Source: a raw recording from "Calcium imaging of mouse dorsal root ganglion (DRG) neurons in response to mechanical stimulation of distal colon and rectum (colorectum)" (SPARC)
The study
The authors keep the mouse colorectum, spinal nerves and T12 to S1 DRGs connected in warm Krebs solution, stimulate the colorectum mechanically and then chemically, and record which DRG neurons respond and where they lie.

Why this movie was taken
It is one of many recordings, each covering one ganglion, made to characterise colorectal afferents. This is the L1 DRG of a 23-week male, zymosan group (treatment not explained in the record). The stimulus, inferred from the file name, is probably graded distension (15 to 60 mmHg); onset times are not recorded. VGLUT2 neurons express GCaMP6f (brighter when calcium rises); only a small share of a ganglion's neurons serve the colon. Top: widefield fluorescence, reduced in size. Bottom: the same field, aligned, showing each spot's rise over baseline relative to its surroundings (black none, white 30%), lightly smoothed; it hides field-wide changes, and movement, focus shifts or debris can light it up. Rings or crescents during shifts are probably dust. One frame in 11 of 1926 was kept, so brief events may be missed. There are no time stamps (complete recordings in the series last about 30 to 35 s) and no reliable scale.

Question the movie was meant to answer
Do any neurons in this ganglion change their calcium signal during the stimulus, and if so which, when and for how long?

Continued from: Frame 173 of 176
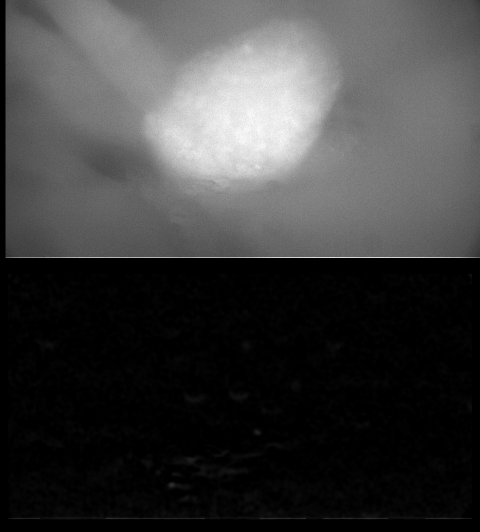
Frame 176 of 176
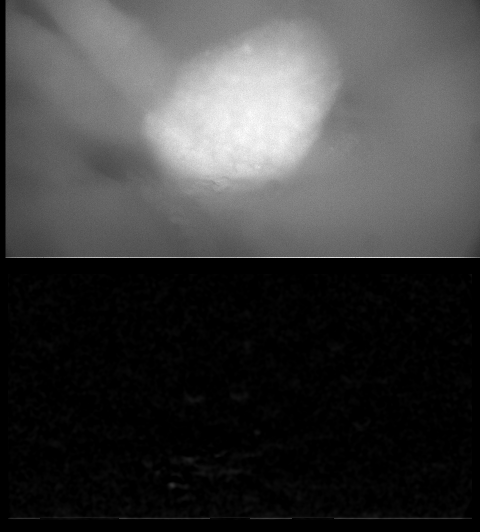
The ganglion ends the recording with little activity, as its remaining active neurons lose some calcium over probably about half a second. The soma toward the wrinkled edge holds its signal briefly, then dims by about a third, so its latest burst is probably ending. The deeper side neuron falls to a trace. The faint spot in the far half dims only slightly, so a weak, recent rise there remains likely. Crescents and streaks are steady in position, and the grainier final map probably reflects the end of its smoothing rather than the tissue.

Across the movie, about nine somata changed their calcium at different times. One bright side neuron held a plateau of more than 8 s, its deeper neighbour stayed active far longer, and the later wrinkled-edge cell fired in repeated bursts. The ganglion itself was displaced four times, for about 5 s each and farther every time, very probably by graded distension. No neuron repeated its response across the four steps, and several fired in the pauses, so most of this activity looks spontaneous rather than driven by the colon. The bright side neuron, which began just after the third step, is the least unlikely candidate.

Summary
Sensory neurons in the L1 ganglion carry spikes from peripheral endings. Spikes open calcium channels in the soma, GCaMP6f brightens, and it dims again as pumps and exchangers clear the calcium. Times assume about 32 s for the recording. About nine somata change, at different times. Two near the far margin are active from the start to about frame 60, one of them flaring again near frame 72. A side cell (frames 53 to 82) and a cell toward the wrinkled edge (65 to 79) follow. A second side neuron then holds a plateau of more than 8 s (85 to 132). Its deeper neighbour starts slightly earlier and stays raised almost to the end, about 17 s. A second wrinkled-edge cell fires in bursts from about frame 101, and a weak rise appears in the far half from about frame 165.

The whole ganglion also moves in four steps, at frames 10 to 36, 46 to 72, 82 to 107 and 117 to 143. Each is held for about 5 s and is larger than the one before. Published work on a closely similar preparation used 5 s steps of 15, 30, 45 and 60 mmHg (PMC6513768). Two other distension recordings of this ganglion show the same four growing steps, and a mucosal shear recording shows none. The movement therefore very probably marks the distension, although pressure itself is not recorded.

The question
Some neurons clearly change calcium during the recording, by about 2 to 9% over their surroundings, and the rises survive tissue jumps. None follows the four distension steps. The far-margin cells fire before, during and between the first two. The later wrinkled-edge cell bursts in a pause and again after the last step. The bright side neuron starts half a second after the third step, but stays up through the pause and falls silent during the fourth, largest one. In the two other distension recordings it stays quiet. Several of the other cells fire there at different points of the sequence, and the margin cell and the deeper side neuron also fire during shear. Most of this activity therefore looks spontaneous or otherwise not locked to the colon. A convincing graded colonic response is not seen, although one frame in 11 was kept and dim or out-of-focus cells could be missed.

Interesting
First, the ganglion's own movement reports the stimulus. Gut filling probably pulls on the nerves. I am confident of the four steps and fairly sure of the cause. Recording pressure with the video, or repeating it with the nerve slack, would test it.

Second, two adjacent neurons behave differently: the bright one ends its plateau while its deeper neighbour stays on (frames 85 to 176). The later wrinkled-edge cell adds a third pattern, bursts. I am sure of the different patterns, not of the cause. Spontaneous firing can be seen by calcium imaging in DRG neurons and was silenced there by blocking the nerve between the inflamed site and the ganglion (PMC11017743). The same block here, plus retrograde labelling from the colon, would show whether these spikes come from the gut and whether zymosan matters, which one ganglion cannot tell.

Third, the soma nearest the nerve strand stays bright in the raw image throughout (frames 1 to 176), though its small rise ended early. It probably holds more indicator or higher resting calcium, or lies nearer the surface. The persistent brightness is clear, its meaning is not. Calcium-independent GCaMP excitation, or ionomycin followed by a calcium chelator, would separate these.

